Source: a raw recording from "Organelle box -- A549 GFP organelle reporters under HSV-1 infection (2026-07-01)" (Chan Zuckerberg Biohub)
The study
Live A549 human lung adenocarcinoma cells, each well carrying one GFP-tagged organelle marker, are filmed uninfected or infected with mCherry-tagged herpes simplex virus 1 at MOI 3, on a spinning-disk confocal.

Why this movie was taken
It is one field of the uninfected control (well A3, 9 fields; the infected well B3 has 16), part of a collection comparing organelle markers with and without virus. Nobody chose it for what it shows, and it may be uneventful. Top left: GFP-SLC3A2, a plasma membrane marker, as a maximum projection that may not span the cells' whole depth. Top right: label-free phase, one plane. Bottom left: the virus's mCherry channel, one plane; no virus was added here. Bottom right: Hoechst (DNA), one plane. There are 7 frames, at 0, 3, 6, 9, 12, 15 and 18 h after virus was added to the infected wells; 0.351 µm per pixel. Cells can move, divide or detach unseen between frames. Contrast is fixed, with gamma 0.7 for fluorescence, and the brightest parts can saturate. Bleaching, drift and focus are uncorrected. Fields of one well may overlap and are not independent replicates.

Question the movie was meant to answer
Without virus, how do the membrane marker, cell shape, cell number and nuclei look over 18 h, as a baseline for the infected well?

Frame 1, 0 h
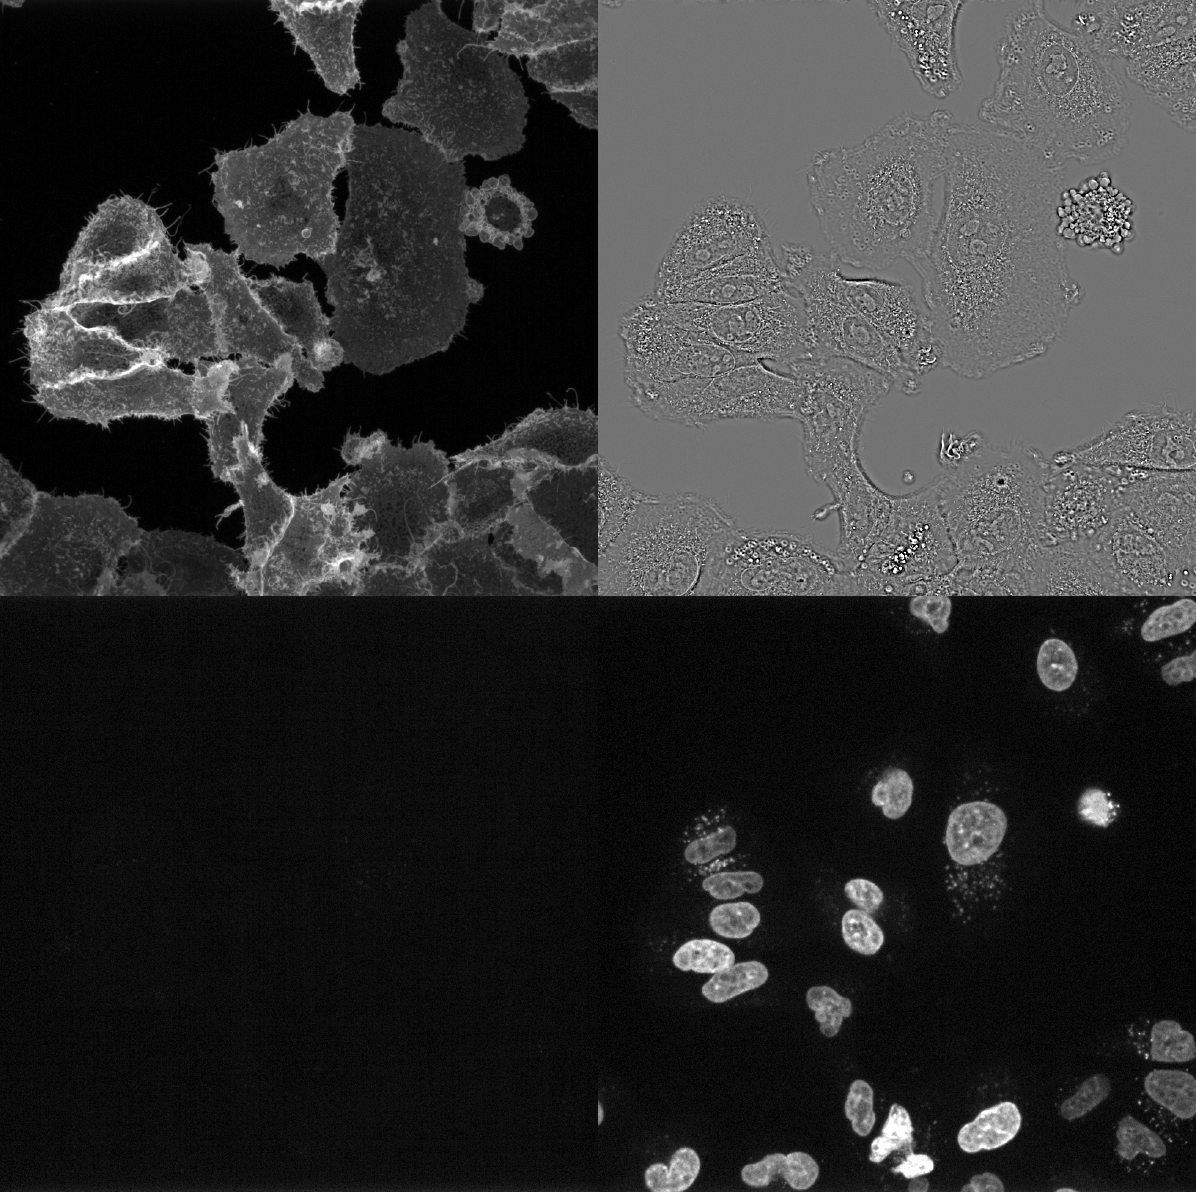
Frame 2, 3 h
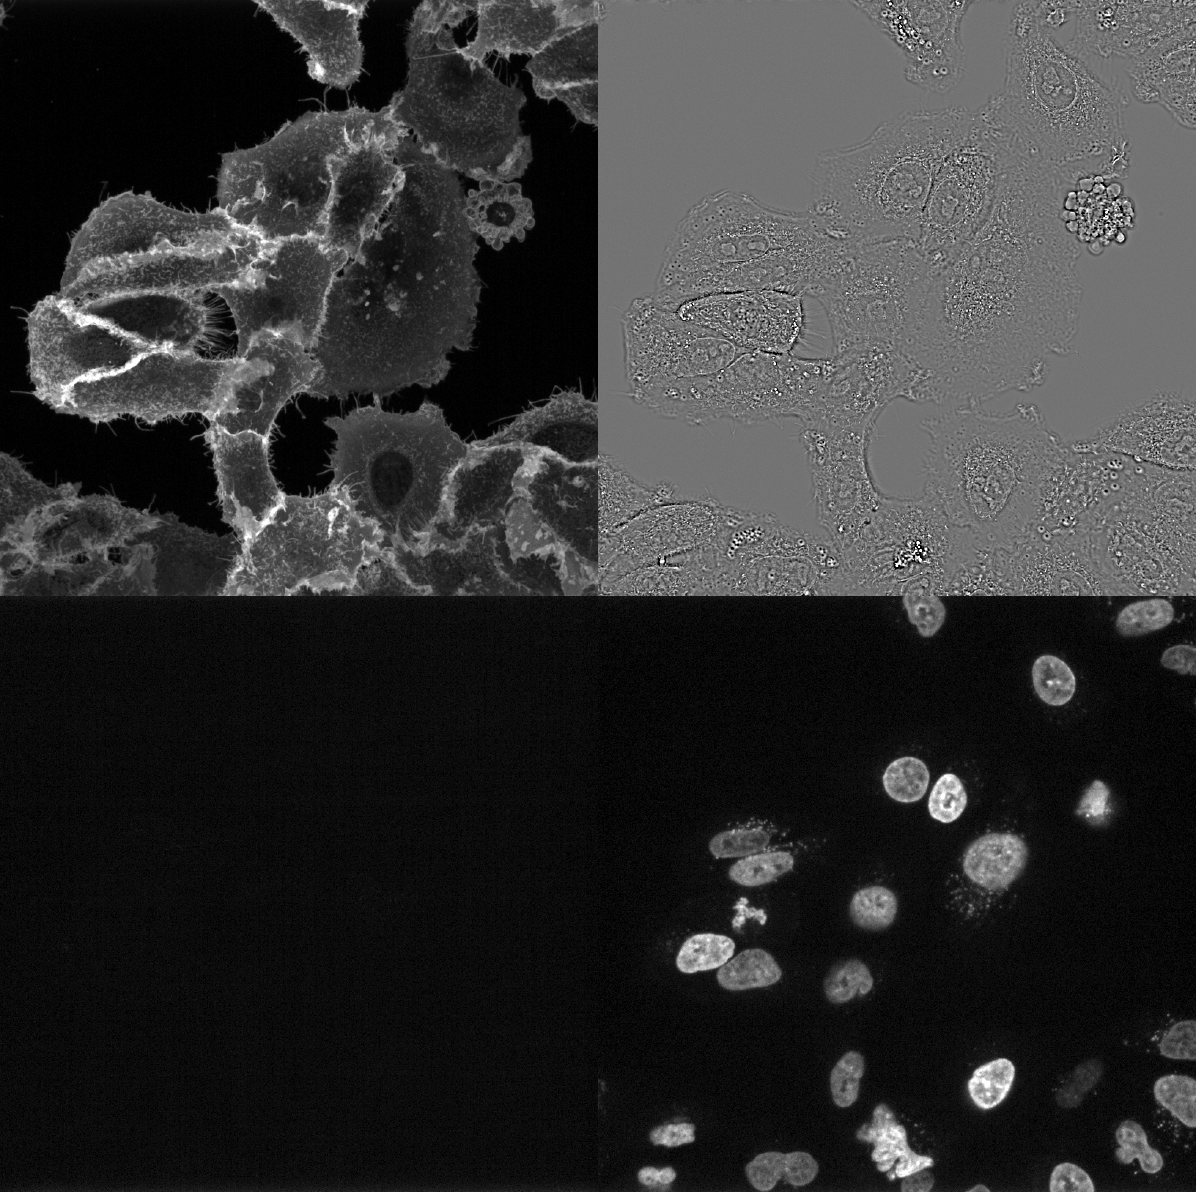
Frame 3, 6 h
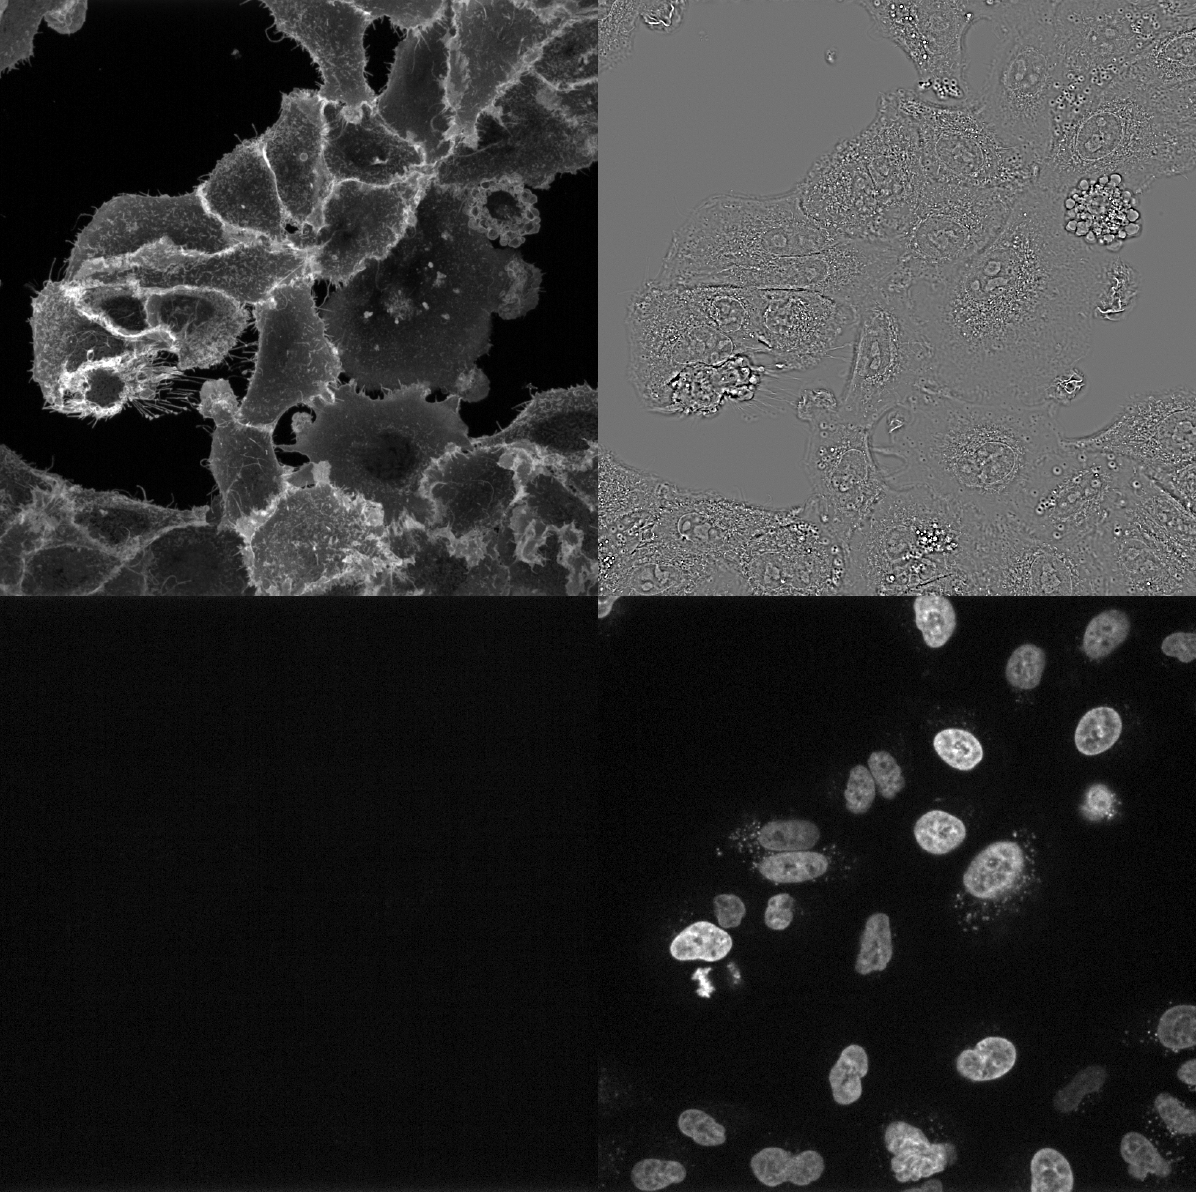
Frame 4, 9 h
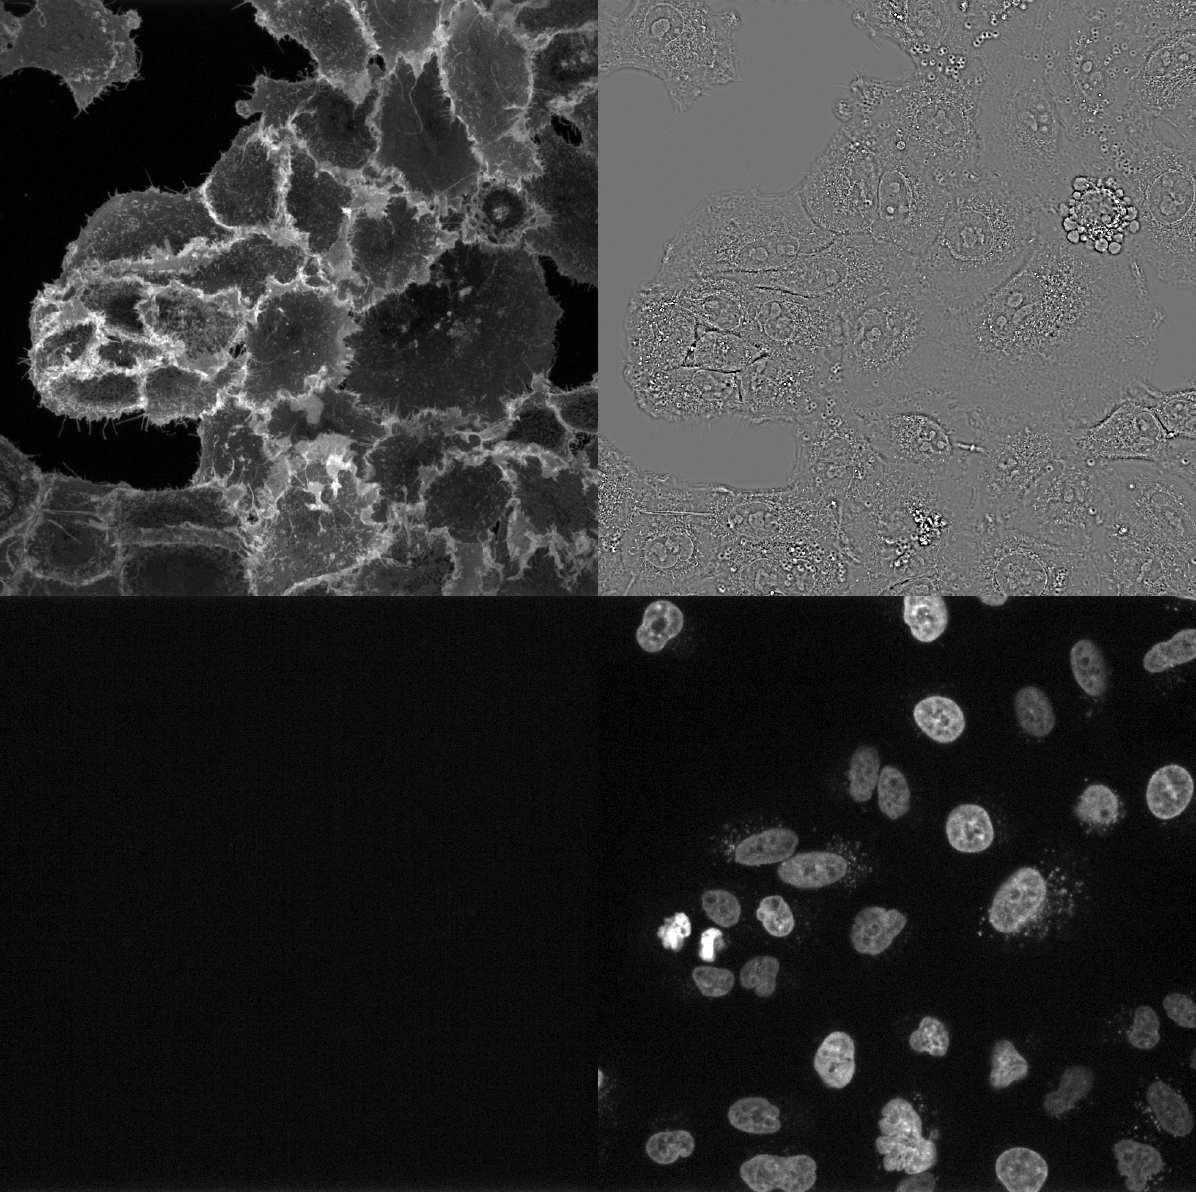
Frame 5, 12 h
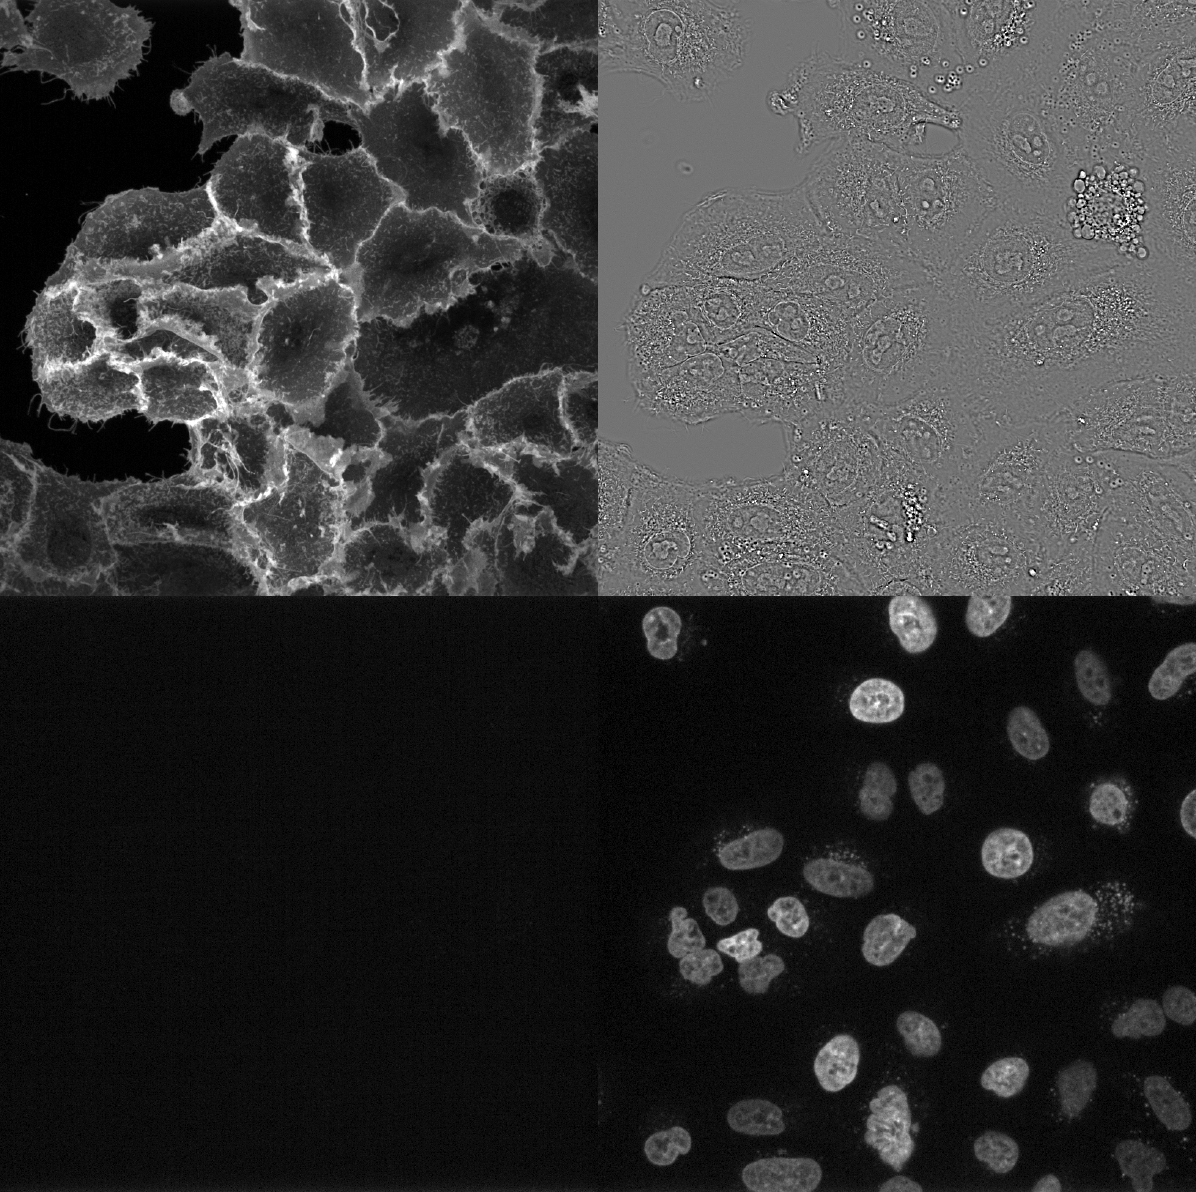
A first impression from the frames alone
A blebbed cell with compact DNA regains an interphase-like nucleus and a spread outline, but keeps its ring of vacuoles. At 0-6 h SLC3A2 lines a rosette of blebs or vacuoles around one compact DNA mass. By 9 h the nucleus is larger and smoother, and by 12 h SLC3A2 outlines a polygonal cell in contact with neighbours. The nucleus roughly doubles in area by 18 h. This is the reverse of apoptotic condensation. Phase still shows a ring of refractile vacuoles, which widens up to 18 h, so recovery is partial: the nucleus and adhesion recover while the vesicles persist. Anastasis-like recovery, late attachment after plating, or macropinocytic vacuolation all fit. If such cells occur without virus, a rounded, vesiculated cell is not specific to HSV-1.

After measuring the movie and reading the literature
Knobbly round cell flattens among its neighbours
In a dish without virus, two rounded cells studded with vesicle-like knobs later looked flatter and showed wider nuclei, so they were probably alive, but nothing shows that they had ever begun to die.

No death marker, DNA z-stack or granule dye was imaged, so neither recovery from apoptosis nor nuclear flattening can be tested here. What can be checked is the shape change, and it is there.

In this uninfected field one cell begins as an isolated rosette: SLC3A2-GFP draws roughly 3-4 µm knobs around a small nucleus, and phase shows a body packed with granules. It stays so to 6 h. At 9 h neighbours have closed in; at 12-18 h it is a polygonal member of the layer, still ringed by granules. The patch moves under 5 µm between frames and holds one nucleus throughout, so substitution by a neighbour is unlikely.

The nucleus grows from 112 to 223 µm2 at half-maximum, or 163 to 250 at a fixed threshold; neighbours stay flat. "Roughly doubles" is thus 1.5-2x.

A second cell, in A_3_6, spreads between 3 and 9 h while its nucleus widens from 136 to 250 µm2. So 2 of 2 rosette cells that I noticed in four uninfected fields changed this way, but only 1 of 2 kept its granules. They share a well and were picked by eye; this is no frequency.

Several results go against a simple account. Integrated Hoechst is not conserved in either cell, and the second nucleus brightens as it widens, so the single optical plane produces part of the growth. Between 6 and 9 h the first nucleus grew faster than the granular body. The late dark holes in the membrane signal could not be matched to the phase granules, so what the granules are is open.

Could the image format have produced it? The GFP maximum projection overlays membranes from different heights, so at 9 h the neighbours' edges may draw part of the outline. From 12 h the single-plane phase granule zone is itself polygonal, which projection cannot explain. Three-hour gaps could hide brief rounding or division.

The best reading is a live, poorly spread, granule-rich cell that flattens. The nearest work I opened is PMC4177564, where nuclear and cell projected areas rise together in spreading; PMC6414319 shows blebbing cells spreading after plating. Anastasis papers (PMC10329692; PMC6170572) describe similar reversal, but with a stimulus, a healthy start and death markers. "Regains" is inference: nothing before 0 h was filmed. What remains new is only the slow pace and, in one cell, retained granules.

For the baseline: two such rounded cells existed without virus and were not lost, so this shape was not specific to infection in this well.

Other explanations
1) Focus or optical sectioning accounts for most of the nuclear growth, with only modest spreading: about 12%. For: integrated Hoechst is not constant; blurred nucleus at 3 h; the A_3_6 nucleus brightens as it widens. Against: neighbours flat; growth persists over the last four frames; the phase outline changes independently.
2) Ordinary blebbing in late attachment, as the whole account: about 9%. For: blebbing cells spread once blebs stop (PMC6414319). Against: usually within about an hour of plating; neighbours are already spread at 0 h.
3) Anastasis: about 6%. For: compact nucleus and knobs, both reversed. Against: no stimulus, no healthy state filmed before 0 h, no nuclear fragmentation, no death marker; the A_3_6 nucleus was not bright at 0 h (0.28).
4) A neighbour over or under a dead rounded cell: about 4%. Against: single nucleus in the ring, small displacement. Not fully excluded, as DNA and phase are one plane each.
5) Abnormal mitotic exit: about 4%. Against: no chromosome figure or daughter pair at any sampled time.

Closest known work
Nearest: PMC4177564 (opened, passages): cell and nuclear projected areas rise together as mesenchymal stem cells spread and fall on trypsin detachment. Same: wider nucleus with spreading. Differs: cell type, controlled spreading, no granule rosette. 
PMC6414319 (opened, passages): plated stem cells bleb, stop, attach and spread; dynamic blebs distinguished from apoptotic. Differs: much faster, no persistent granules.
PMC10329692 (opened, passages) and PMC6170572 (opened, passages): recovery from shrinkage, blebbing and nuclear condensation after a toxic stimulus is removed. Differs: stimulus, healthy start and death markers, all missing here.
PMC6922317 (abstract only): refractive-index maps identify lipid droplets; a lead only.
Left as new: only the slow (hours) pace and, in one cell, granules kept through the change.

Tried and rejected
Neighbour substitution: unlikely on continuity and single nucleus. Field-wide threshold or bleaching drift as sole cause of nuclear growth: rejected, neighbours' median area flat. Late GFP holes being the phase granules: not supported; phase at holes vs rotated controls 118 vs 115 at 9 h, 120 vs 115 at 12 h (se 3), 115 vs 115 at 15 h, 114 vs 114 at 18 h, and shifted correlations were weak (mean 0-6 h maximum 0.16, 9-18 h maximum 0.09). Granule-triggered GFP profiles: little different from random; a check stopped on an error. Granule peaks in the ring rose 38 to 59, but later frames may include neighbours, so no increase is claimed. Persistent granule clusters in main and A_3_0: not the same transition. Phase-texture detection: not specific, so no frequency is claimed. A final search for spontaneous anastasis was refused, limit reached.

